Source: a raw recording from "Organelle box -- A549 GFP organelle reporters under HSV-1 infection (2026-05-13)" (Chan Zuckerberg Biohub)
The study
Live A549 human lung adenocarcinoma cells, each well carrying one GFP-tagged organelle marker, were left uninfected or infected with mCherry-tagged herpes simplex virus 1 at MOI 3 and imaged every 3 h on a spinning-disk confocal. The collection allows organelles to be compared with and without infection.

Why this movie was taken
It is one of 9 uninfected control fields (well D5) for the RAB11A marker; infected fields come from well C5. Nobody chose it for what it shows. Top left: GFP-RAB11A (recycling endosomes), a maximum projection that may not span the cells' whole depth. Top right: label-free phase reconstructed from brightfield, one plane. Bottom left: the virus's mCherry channel, one plane; no virus was added here. Bottom right: Hoechst (DNA), one plane. Seven frames, at 0, 3, 6, 9, 12, 15 and 18 h after virus was added to the infected wells; later frames had no cells in focus and were cut. 0.352 µm per pixel. Fluorescence is shown at fixed contrast with gamma 0.7; the brightest parts can saturate. There is no correction for bleaching, drift or focus. Cells can move, divide or detach unseen between frames.

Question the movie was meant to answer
Without virus, what do the RAB11A signal, cell shape, cell number and nuclei look like over 18 h, and does anything change?

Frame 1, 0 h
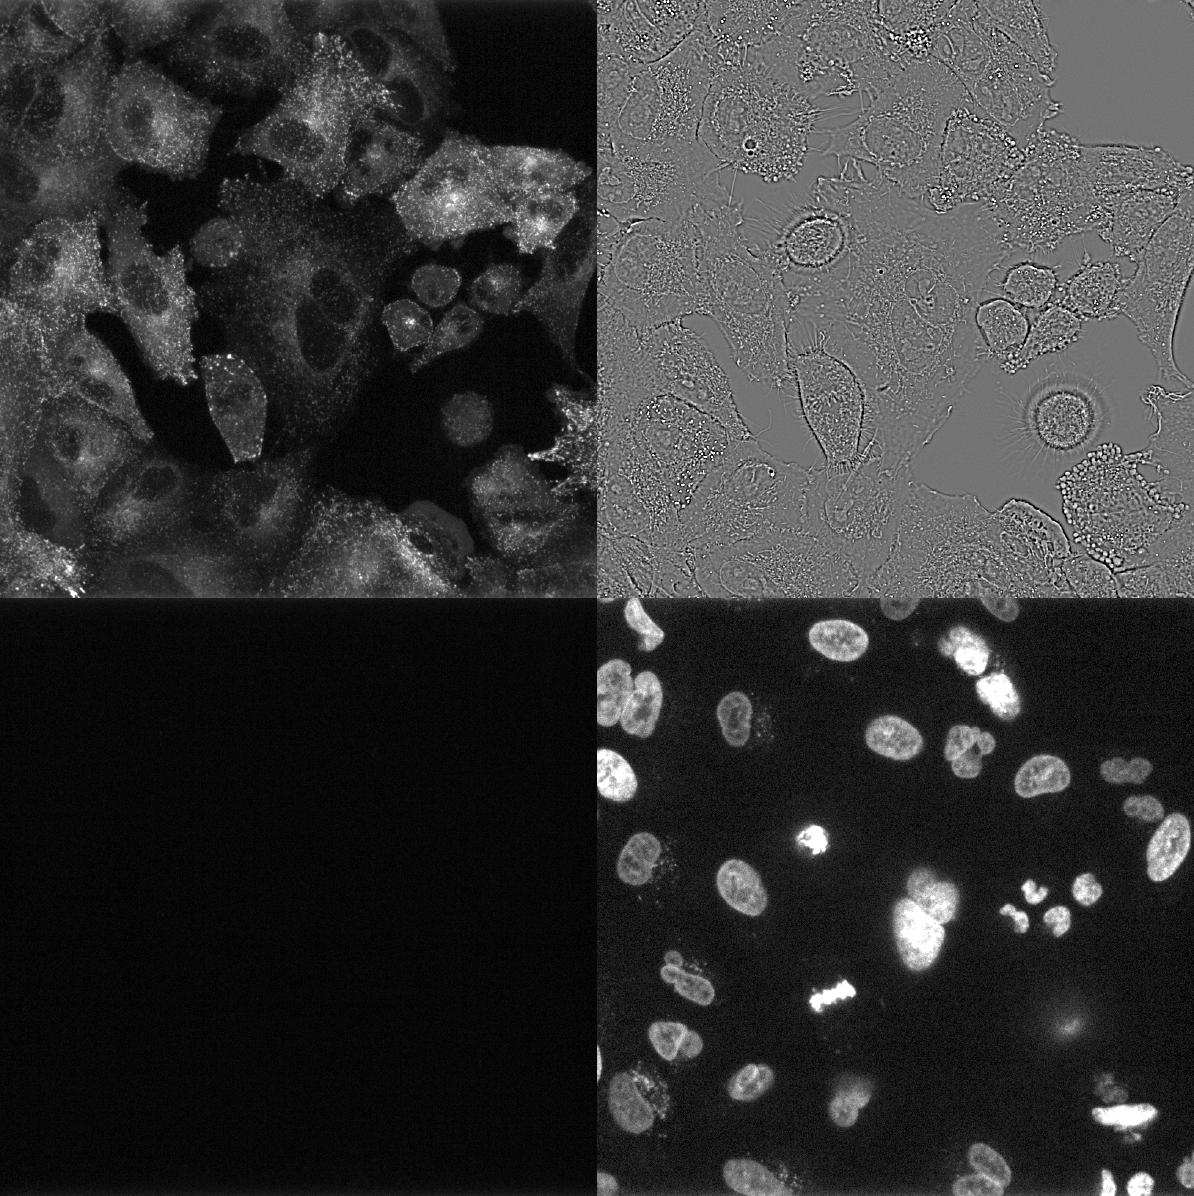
These A549 lung carcinoma cells carry GFP-RAB11A, a small GTPase on recycling endosomes. RAB11A vesicles normally return internalised receptors and membrane to the surface, shuttling between a compartment near the centrosome and the cell edge; in other work, RAB11 also supports spindle organisation and the end of cytokinesis. Herpesviruses draw on host membrane traffic, so this uninfected well shows what 18 h of culture does alone. The mCherry channel is dark, as expected without virus.

The culture is a patchy, proliferating sheet. Spread cells hold scattered RAB11A puncta, many near their margins, and a few concentrate them in a bright juxtanuclear spot, probably the pericentrosomal compartment. Expression differs between cells. One tapered cell is in metaphase, its chromosomes aligned in a plate; a rounded neighbour has condensed chromosomes, and retraction fibres still anchor it. Another round cell, its DNA out of focus, is probably mitotic too.

Four small clustered cells with compact, lobed nuclei look newly divided, either from two divisions or one multipolar division. Many other nuclei are lobed or fragmented, and one very large cell appears binucleate, so abnormal chromosome segregation or nuclear shape already exists without virus. The cytoplasmic Hoechst specks beside some nuclei are of uncertain origin.

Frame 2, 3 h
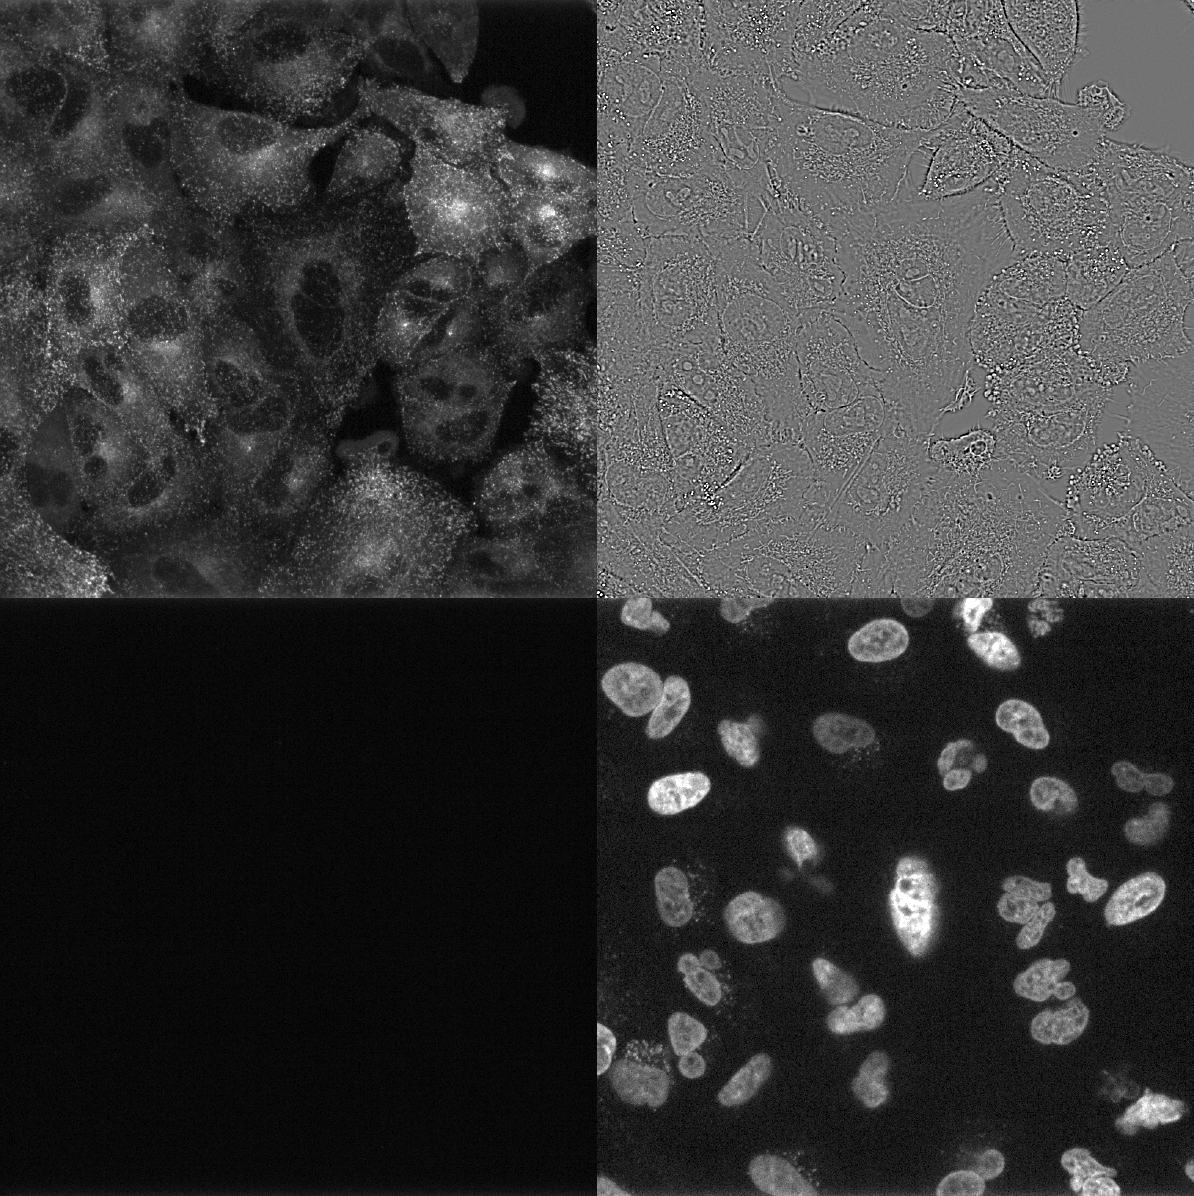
The mitotic cells seen at 0 h have left mitosis. Where the metaphase cell stood, two nuclei now lie side by side in flattened cytoplasm, most likely its daughters. The round cell whose DNA was out of focus has been replaced by a spread cell with two lobed nuclei, which supports the mitosis reading. No clear boundary separates these nuclei, so cytokinesis may have failed or be unfinished. The other condensed cell has probably also exited, leaving a small, irregular nucleus with faint DNA pieces nearby that could be missegregated chromatin. Near the top edge, a cell has chromatin in separate clumps and RAB11A signal with no nuclear shadow, so it is probably in late prophase or prometaphase.

The four-cell cluster is spreading, and its nuclei have enlarged as chromatin decondenses, but they remain lobed. Spreading and migration have closed most gaps: cell-free area falls from about 9–14% to 3–4% of the field.

RAB11A keeps its dispersed puncta, and several cells at upper right hold strong juxtanuclear pools, so recycling compartments look broadly unchanged. The mCherry channel stays dark.

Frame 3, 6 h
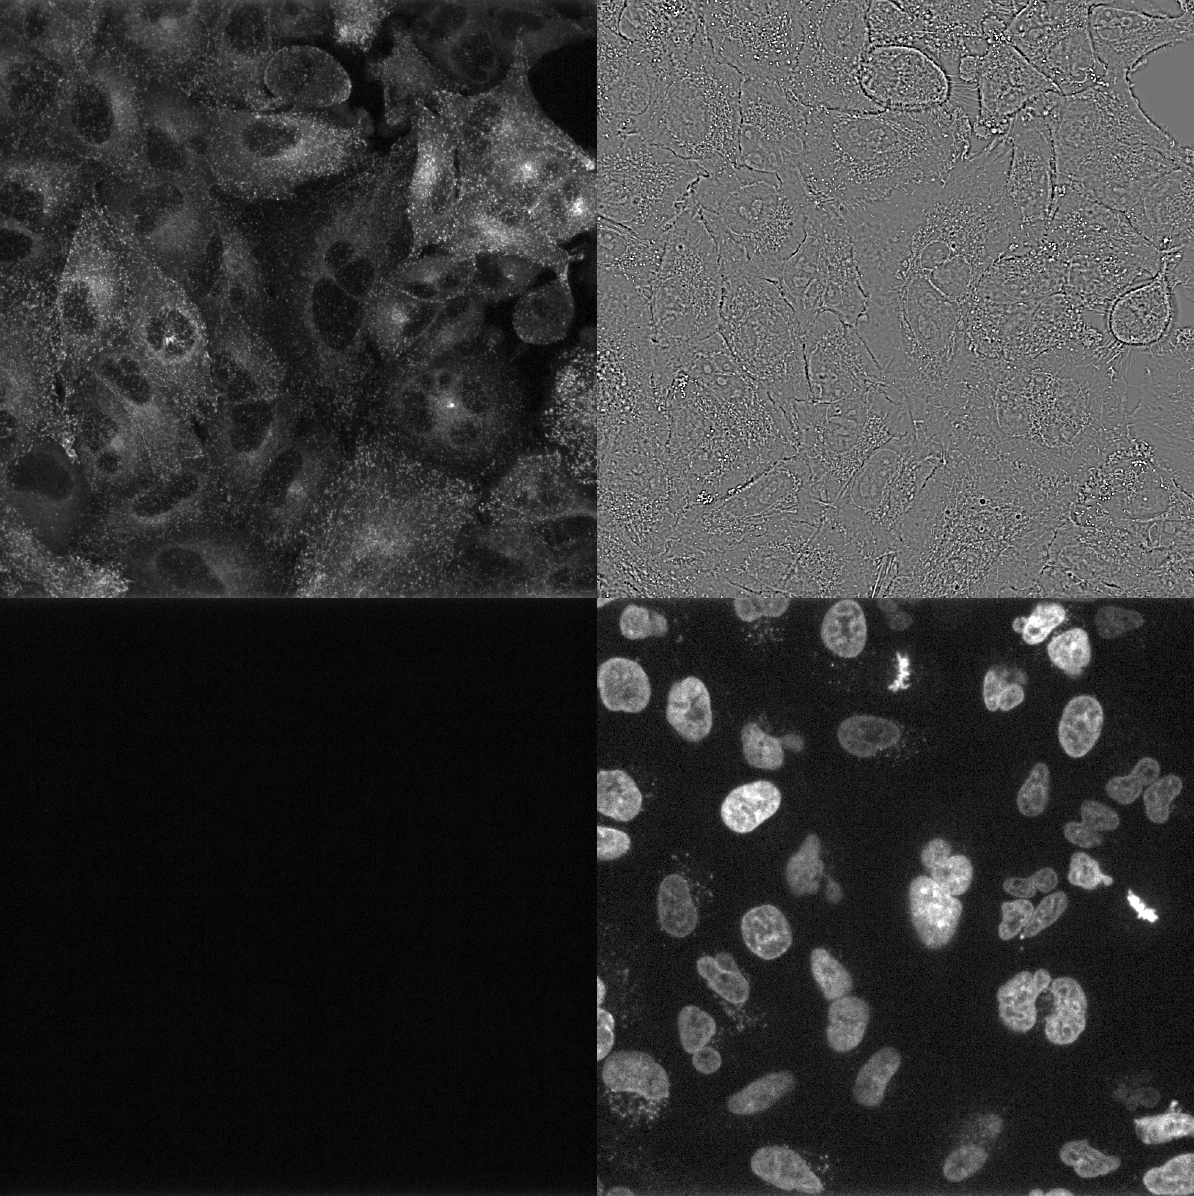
Division continues in this uninfected sheet: two cells are now in metaphase, one near the top and one beside the small-cell cluster. The second was a flat cell with an intact nucleus at 3 h, so it rounded up and aligned its chromosomes within the interval, while retraction fibres held it to the substrate. Both show mostly diffuse RAB11A with no single juxtanuclear pool, consistent with the recycling compartment dispersing or reorganising in mitosis. The condensing cell at the top edge at 3 h cannot be followed with confidence.

The cell with two lobed nuclei now looks truly binucleate: enlarged nuclei flank one bright RAB11A focus, probably around the centrosomes, with no boundary between them. This strengthens the case for failed cytokinesis. The giant cell's DNA again shows one large nucleus and two smaller lobes, much as at 0 h, so the single mass at 3 h was overlap or nuclear movement rather than fusion or division.

Migrating cells have moved into much of the upper-right gap. Interphase RAB11A puncta persist, and mCherry stays dark.

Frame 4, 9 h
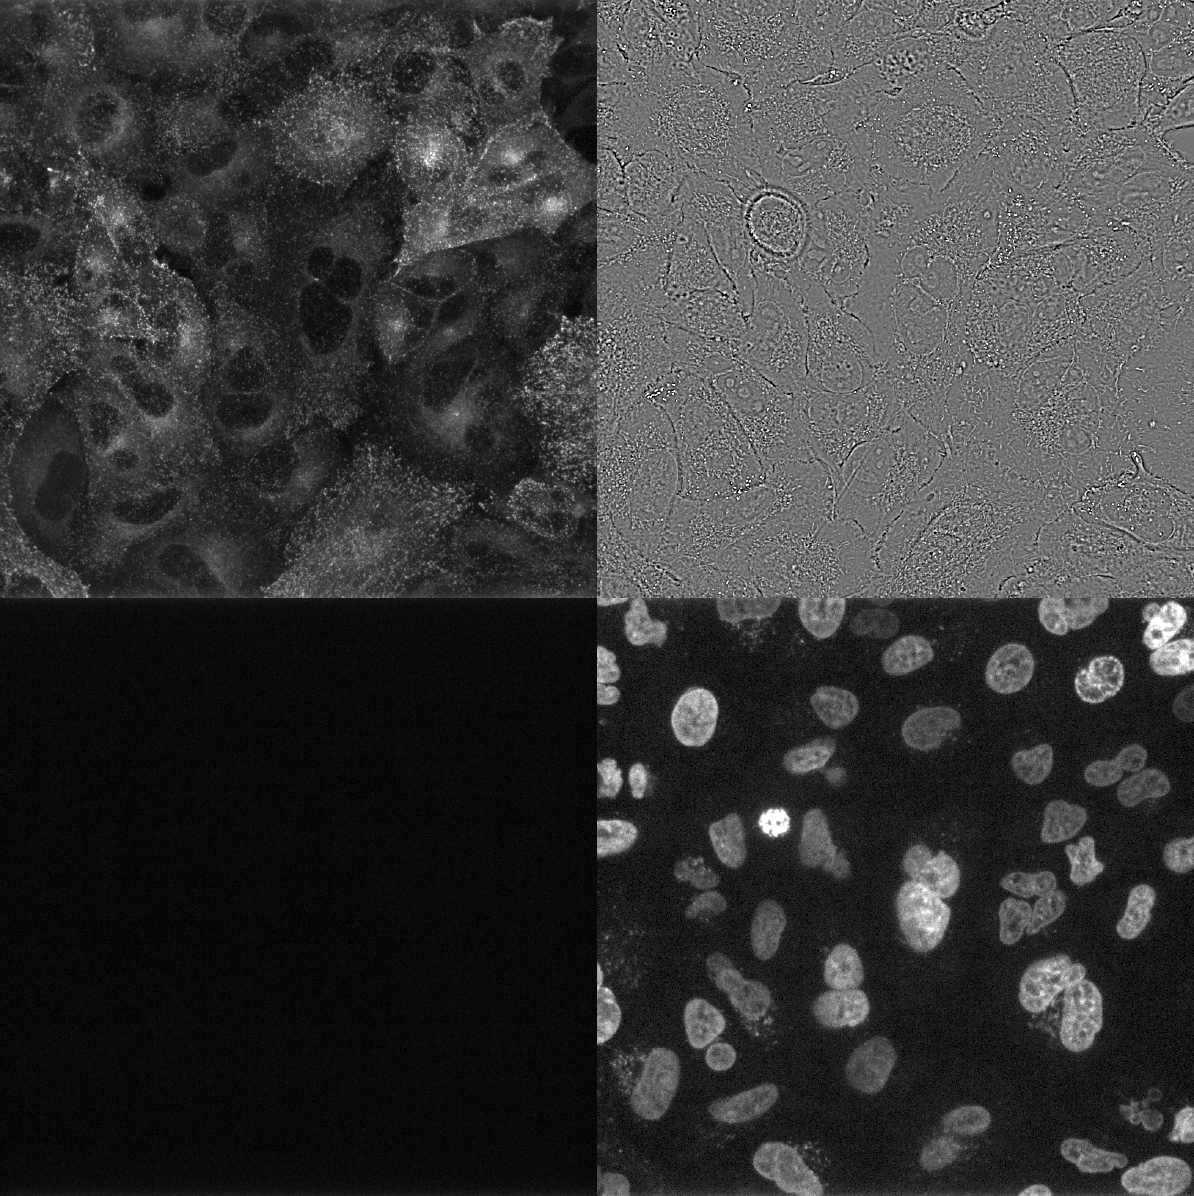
Mitosis keeps cycling through this uninfected sheet. Both metaphase cells from 6 h have left mitosis and respread. Beside the small-cell cluster, two nuclei in flat cytoplasm are probably one pair of daughters; the upper pair cannot be assigned because its neighbours have migrated. A newly rounded cell holds its chromosomes in a compact ring-like rosette, so it is in prometaphase or in a metaphase seen down the spindle axis. Its RAB11A is dim, without a clear juxtanuclear pool, as in the earlier mitotic cells. At upper right, a lobed nucleus with coarsely condensed chromatin looks like prophase.

The binucleate cell remains undivided, as failed cytokinesis predicts. Its small RAB11A focus still sits within a broader patch between the nuclei, though it is dimmer than at 6 h; new Hoechst specks lie there too. The clustered cells keep lobed nuclei, so this shape outlasts mitotic exit.

At lower right, a cell that blebbed at its edges at 0–3 h has contracted to roughly 24 µm across. Its nucleus is a group of pale, smooth, rounded lobes, as it was from 0 h; this is long-standing multilobing or micronucleation rather than fresh apoptotic fragmentation.

Cells have essentially closed the remaining gaps. Interphase RAB11A puncta and pools persist, and mCherry stays dark.

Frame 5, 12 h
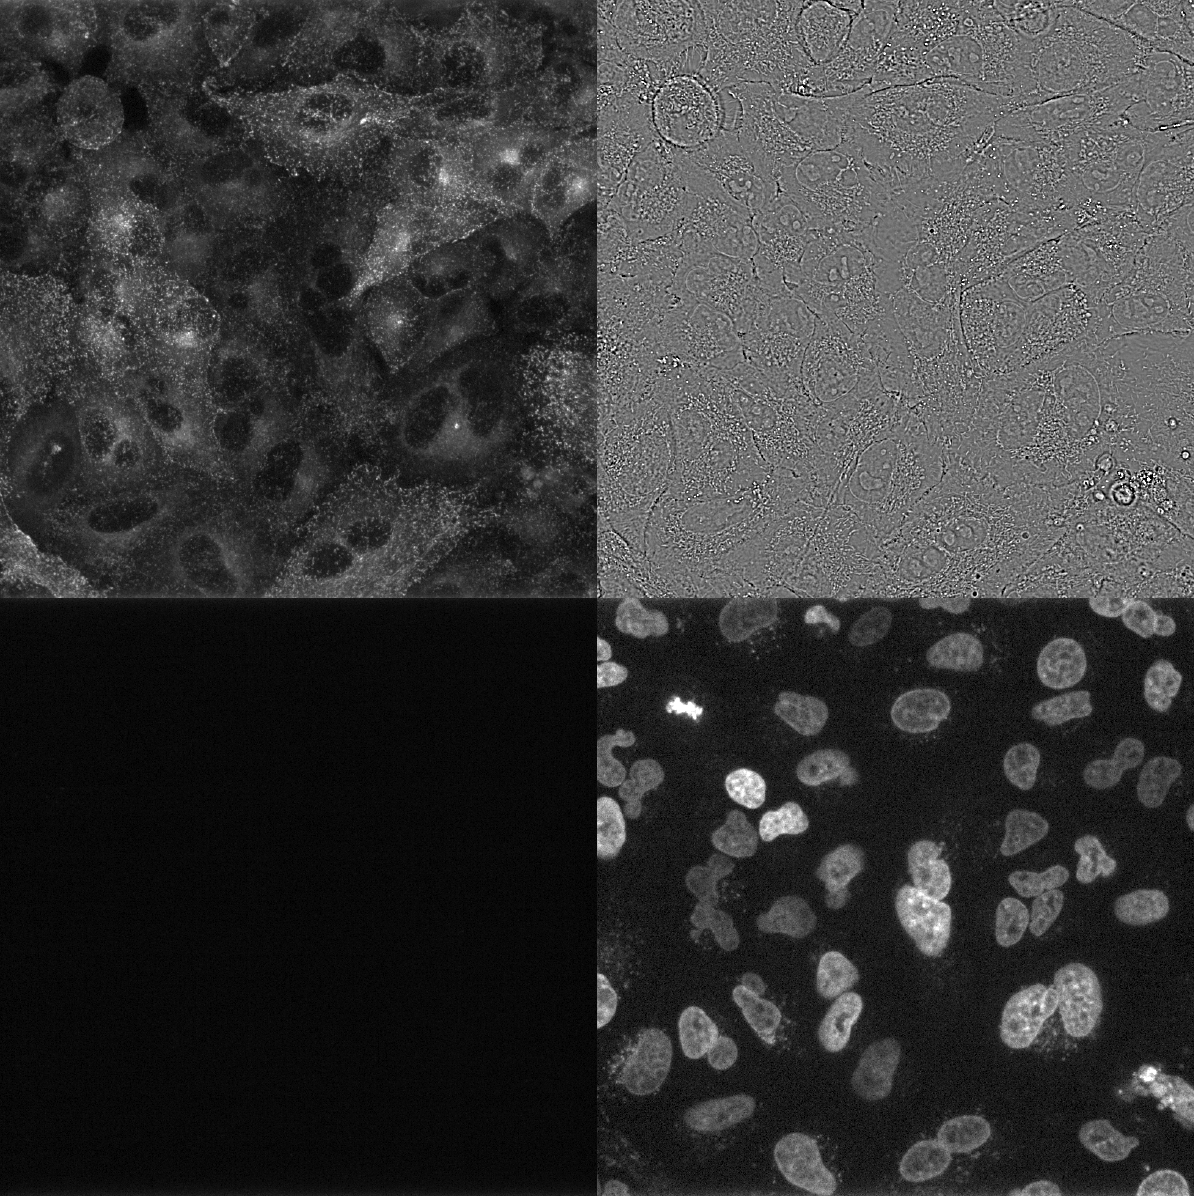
This uninfected sheet keeps dividing, but it now also loses a cell. At lower right, the contracted cell with the multilobed nucleus has most likely broken down into the rounded bodies and bright, compact Hoechst clumps now at its site, and its dense RAB11A puncta are reduced to faint blobs. The condensed DNA and cell fragments are new in this interval and point to apoptosis; its nucleus had been divided into lobes since 0 h, so an earlier faulty mitosis may have contributed. Background death therefore occurs without virus.

The rosette cell has completed segregation: two bright, still compact nuclei lie in respread cytoplasm at its site. At upper left, a flat cell with a large, bright nucleus has rounded into metaphase, leaving gaps around it. Its fine RAB11A puncta are spread through the cell without a juxtanuclear pool. The prophase-like cell's outcome cannot be assigned.

The binucleate cell keeps one compact RAB11A focus in the patch between its nuclei, brighter than at 9 h, so the focus persists while its brightness varies with depth or vesicle load. Its Hoechst specks persist. Elsewhere, recycling compartments remain broadly unchanged, and mCherry stays dark.

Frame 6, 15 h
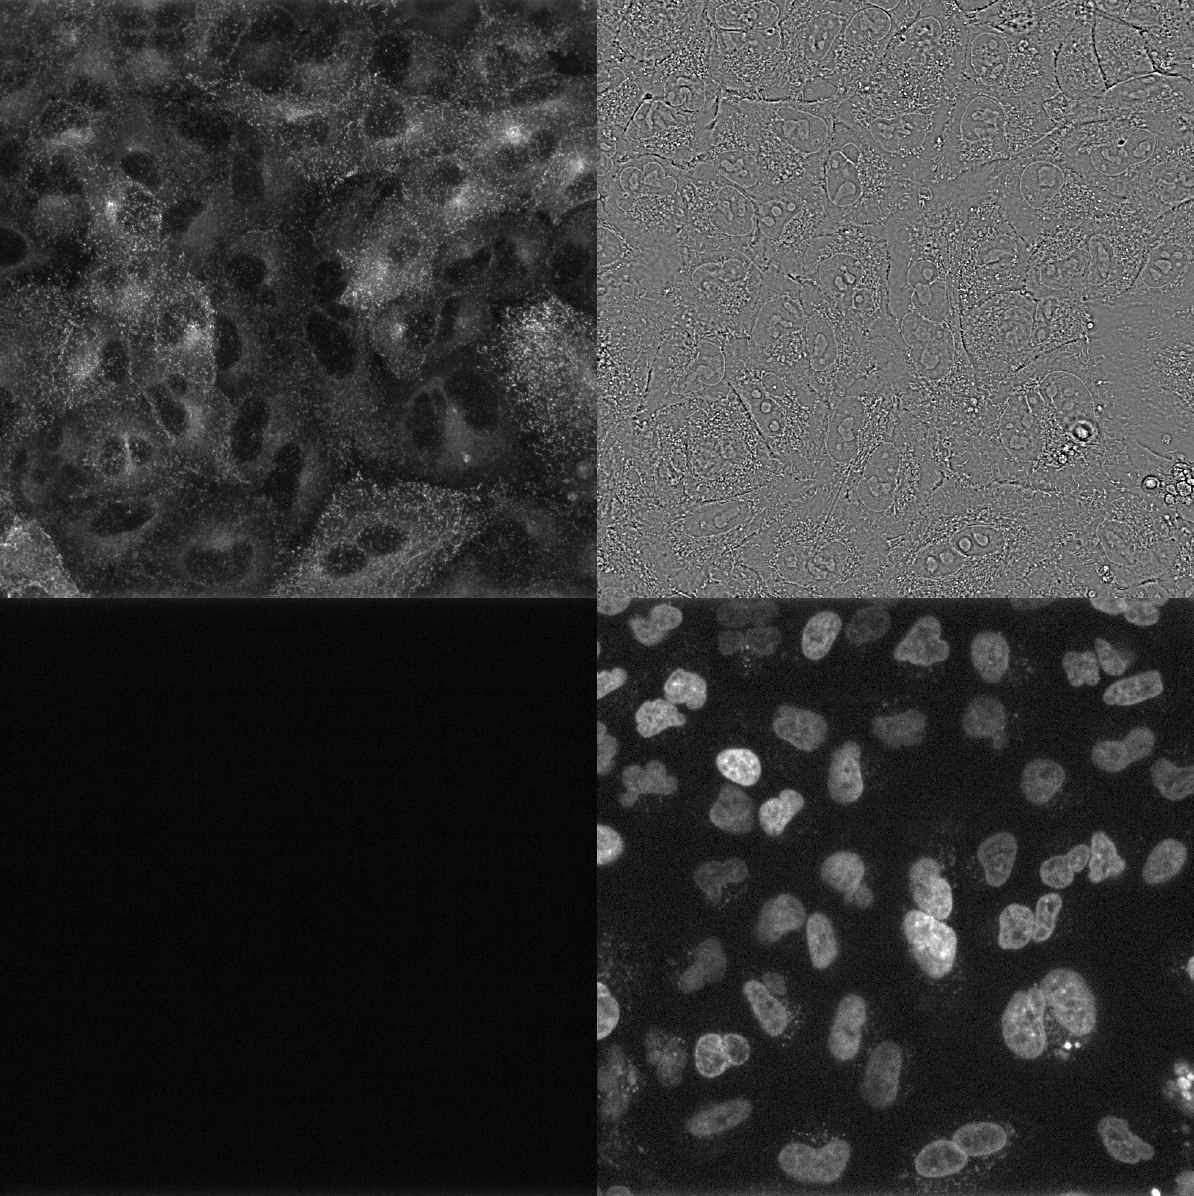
The sheet has finished its visible mitoses: no condensed chromosome plates remain in view. The upper-left metaphase cell has respread, leaving two compact, lobed nuclei that are probably its daughters, and the gaps its rounding opened have closed. A juxtanuclear RAB11A patch lies beside this pair, consistent with the recycling compartment regathering after division. At upper right, two smaller nuclei near the site of a large, coarsely textured one may be another division, but migration makes this uncertain. At lower left, a nucleus with a round satellite lobe has a bright-rimmed outline, and a line of RAB11A lies in the cleft between them.

The dead cell's remains are dispersing. A refractile body and bright Hoechst grains now lie at the binucleate cell, with a small GFP spot close by; this cell may be engulfing apoptotic fragments, as epithelial neighbours can, or debris may simply rest on it. Its original RAB11A focus is still there between the nuclei, but both focus and surrounding patch are dimmer.

At the right edge, a flat cell that has been puncta-rich since 0 h extends further inward. Interphase RAB11A is otherwise broadly unchanged, and mCherry stays dark.

